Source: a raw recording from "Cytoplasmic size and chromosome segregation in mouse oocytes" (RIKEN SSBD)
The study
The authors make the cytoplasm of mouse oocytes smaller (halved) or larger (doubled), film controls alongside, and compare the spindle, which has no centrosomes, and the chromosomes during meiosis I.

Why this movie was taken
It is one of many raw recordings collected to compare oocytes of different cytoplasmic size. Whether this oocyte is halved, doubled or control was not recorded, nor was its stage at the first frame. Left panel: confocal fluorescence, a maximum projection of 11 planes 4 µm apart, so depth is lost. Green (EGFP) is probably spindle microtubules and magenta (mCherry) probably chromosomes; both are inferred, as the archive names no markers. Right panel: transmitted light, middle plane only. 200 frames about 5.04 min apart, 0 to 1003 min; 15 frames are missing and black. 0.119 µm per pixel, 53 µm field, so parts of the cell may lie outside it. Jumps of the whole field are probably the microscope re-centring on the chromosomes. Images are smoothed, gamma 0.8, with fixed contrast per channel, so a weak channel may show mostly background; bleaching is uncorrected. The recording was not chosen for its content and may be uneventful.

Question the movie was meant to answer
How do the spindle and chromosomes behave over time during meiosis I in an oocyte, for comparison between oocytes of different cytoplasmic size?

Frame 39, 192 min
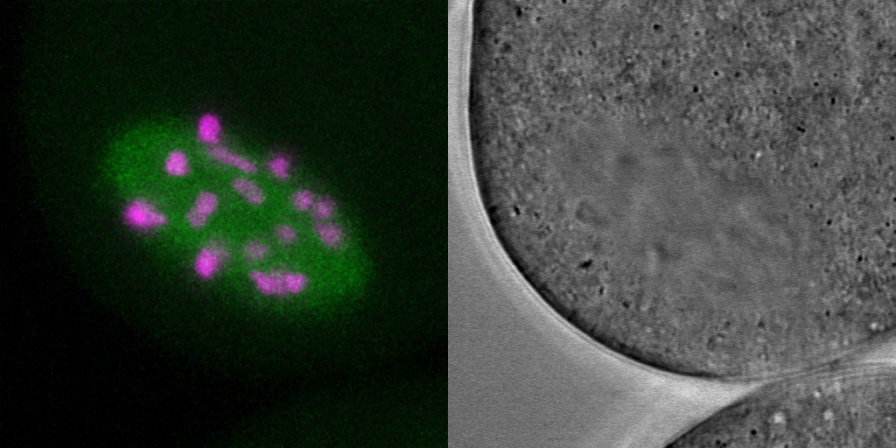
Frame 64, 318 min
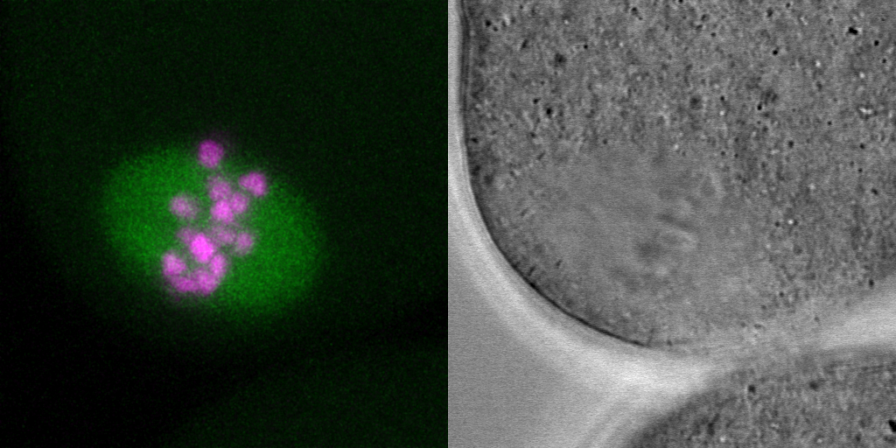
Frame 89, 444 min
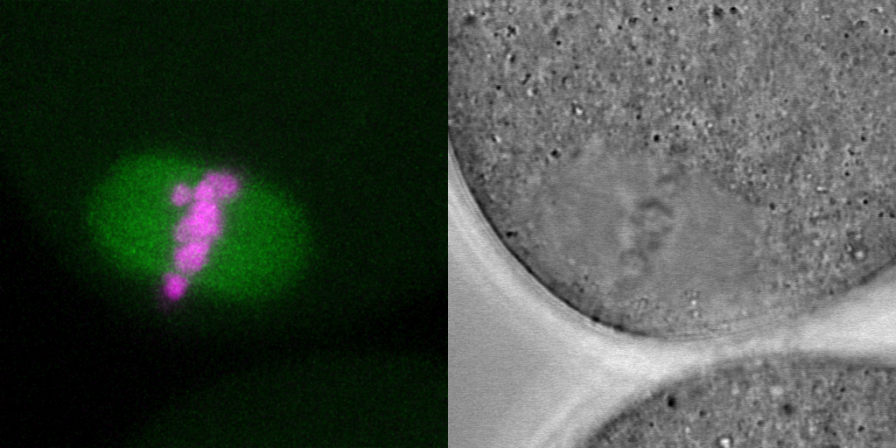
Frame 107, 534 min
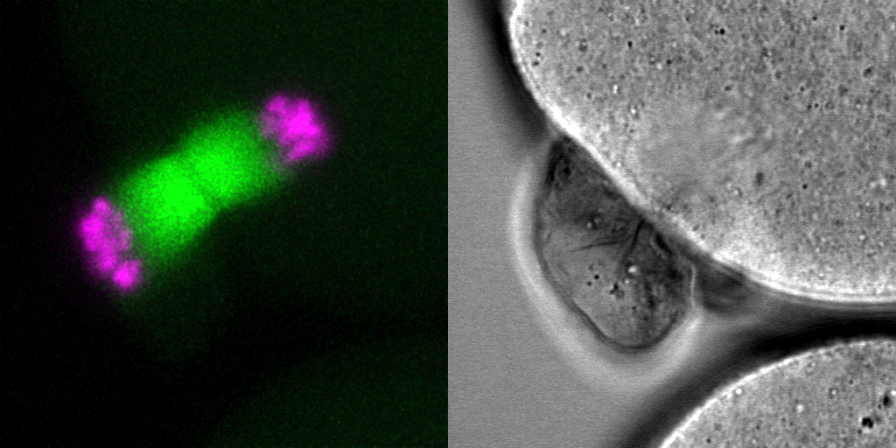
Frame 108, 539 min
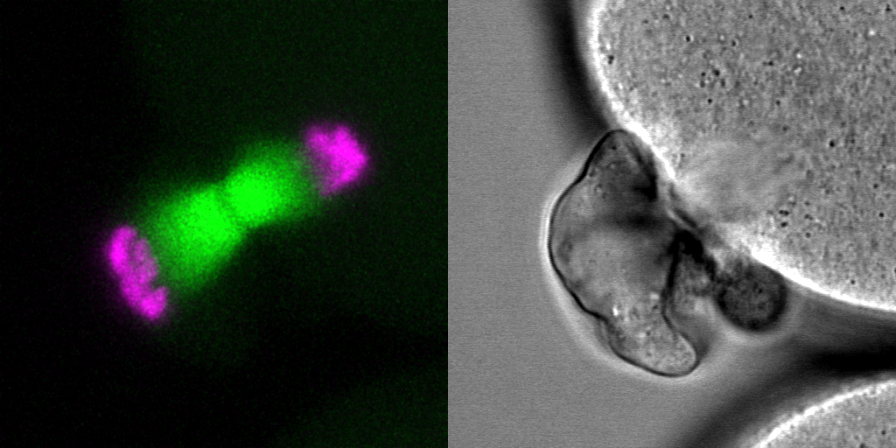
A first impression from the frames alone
The spindle approaches the cortex flank-first, starts anaphase parallel to it, then turns perpendicular during chromosome separation. Seen: the spindle stays within about 20° of parallel to the nearest cortex from 192 to 514 min while its flank nears the edge. Homologues separate at 514 min with the axis still parallel. The axis reaches about 45° by 524 min and 80° by 534 min, while two bulges form. Established: a meiosis I spindle usually brings one pole to the cortex before anaphase; late rotation with two bulges is known for meiosis II. Inference: rotation here may rescue a failed pole-first migration by breaking symmetry between two chromatin-induced cortical caps.

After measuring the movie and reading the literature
Meiosis I spindle lies flat, then turns outward
In this mouse egg cell, and in one of three others checked, the spindle lay on its side near the cell edge, began separating chromosomes there, and then swung one end outward into the polar body within about 20 to 40 minutes, much as already reported for some untreated oocytes.

Two tests the claim would need are missing: true 3D positions, and a direct test for cell roll. Only one maximum projection and one brightfield plane exist, granule tracking failed, and an attempt to estimate the out-of-plane offset was inconclusive. All angles are projected.

A mouse oocyte must bring its first meiotic spindle to the surface and send one chromosome set out in a small polar body, usually end-first. Here the spindle came in sideways. From 176 to 509 min its axis stayed within about 17 deg of the tangent to the nearest edge while its centre moved from 17 to 11 um away. Homologues were apart at 514 min with the axis still 5-6 deg from tangent. It then turned: 30-37 deg at 524 min, 57-59 at 529, 75-82 at 534. The larger of two bulges became the polar body; the smaller became a round body with no detectable chromosomes.

Could projection have produced this? Not the depth change in the plane: from equal depth, one set ended 2.9 um and the other 17.9 um from the edge, which an in-plane roll cannot do. The starting angle is also fairly safe, as the spindle is long in projection with an edge-on plate. The final angle is less safe: the bulges began at another focal level and focus shifted during the turn, in the neighbouring oocyte too.

It repeats in 1 of 3 other movies, so 2 of 4. L8 goes from 3-10 deg to 49-62 deg, with two bulges and a small pinched-off body. L28 appears to turn by eye, but my measurement did not show it, so it is not counted. L23 looks end-first and cannot be scored. Treatment is unrecorded, so nothing links this to cytoplasmic size.

It is also in print. PMC6168559 describes untreated meiosis I oocytes with cortical, non-perpendicular spindles at anaphase onset; where one pole anchors afterwards, protrusion and asymmetric division follow (n=13), and it cites an earlier report of a parallel spindle rotating 90 deg after anaphase. Rotation with paired protrusions is established for meiosis II.

The first reader's mechanism, rescue of a failed pole-first migration by competition between two cortical caps, is untested: two bulges and one winner fit competition, but no actin or myosin is labelled and no failed migration is seen. An alternative normal route is simpler (inference). The source paper's text was unavailable; its abstract does not address this.

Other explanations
(1) In-plane roll of the whole oocyte as sole cause, about 3%: a rigid roll about the cell centre keeps both ends' depths, but one set went 10.4 to 2.9 um and the other 10.8 to 17.9 um from the edge. Granule tracking failed to answer. (2) Tilt, roll or nearest cortex out of the plane explaining much of the apparent change, about 10%. For: bulges lie at another focal level at 519-529 min and focus shifts by 534 min. Against: the neighbouring oocyte's focus changes too, as expected from a stage refocus rather than a roll; projected metaphase length is 25-27 um with an edge-on plate, so the axis lay near the image plane, and an axis in that plane and tangential to the outline is tangential to a sphere at any depth (inference). The final 75-82 deg is less secure in 3D than the starting angle. (3) Rescue of a failed pole-first migration by symmetry breaking between two chromatin-induced caps, about 10% for the rescue part: two bulges with one winner fit competition, and meiosis II has such a mechanism (PMC8448345), but no failed pole-first approach is seen and actin and myosin are not labelled. (4) Effect of altered size or zona removal: not testable, treatment unrecorded; L8 has a zona-like layer, so zona loss is not required.

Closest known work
Nearest: PMC6168559 (opened). Untreated mouse oocytes in meiosis I; cortical non-perpendicular spindles at anaphase onset (midzone-to-cortex 7.1 um, n=14); when one pole anchors after anaphase onset, migration, protrusion and asymmetric division follow (n=13, Fig. 8f caption, Movie 33). Its introduction cites an earlier finding (Elbaz 2010, not opened) of a parallel meiosis I spindle that rotates through 90 deg following anaphase, and itself says parallel seems at odds with pole-first migration. Same: stage, position, timing, outcome. Differs: no angle-over-time trace and no two meiosis I bulges in the passages read. Left as new: only the time course and perhaps the second, pinched-off bulge. Meiosis II parallels: PMC3179692 (opened), PMC8448345 (opened), PMC3690527 (opened; two protrusions in meiosis II, one cap in meiosis I). PMC7341875 (opened) includes only spindles that keep their orientation.

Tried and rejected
Granule registration with rotation to test for a roll: recovered a synthetic 30 deg turn (r=0.99), but real cytoplasm gave r=0.17-0.27 with no stable angle, so it says nothing. Brightfield edge against green silhouette to estimate the out-of-plane offset: offsets of -0.6 to 0.5 um in this movie, no usable rows in many frames, so inconclusive. Local edge tangent after 519 min: follows the protrusion. Automated angles and depths in L28: unreliable edge, end-on spindle, inliers 0.16-0.33 from frame 92.

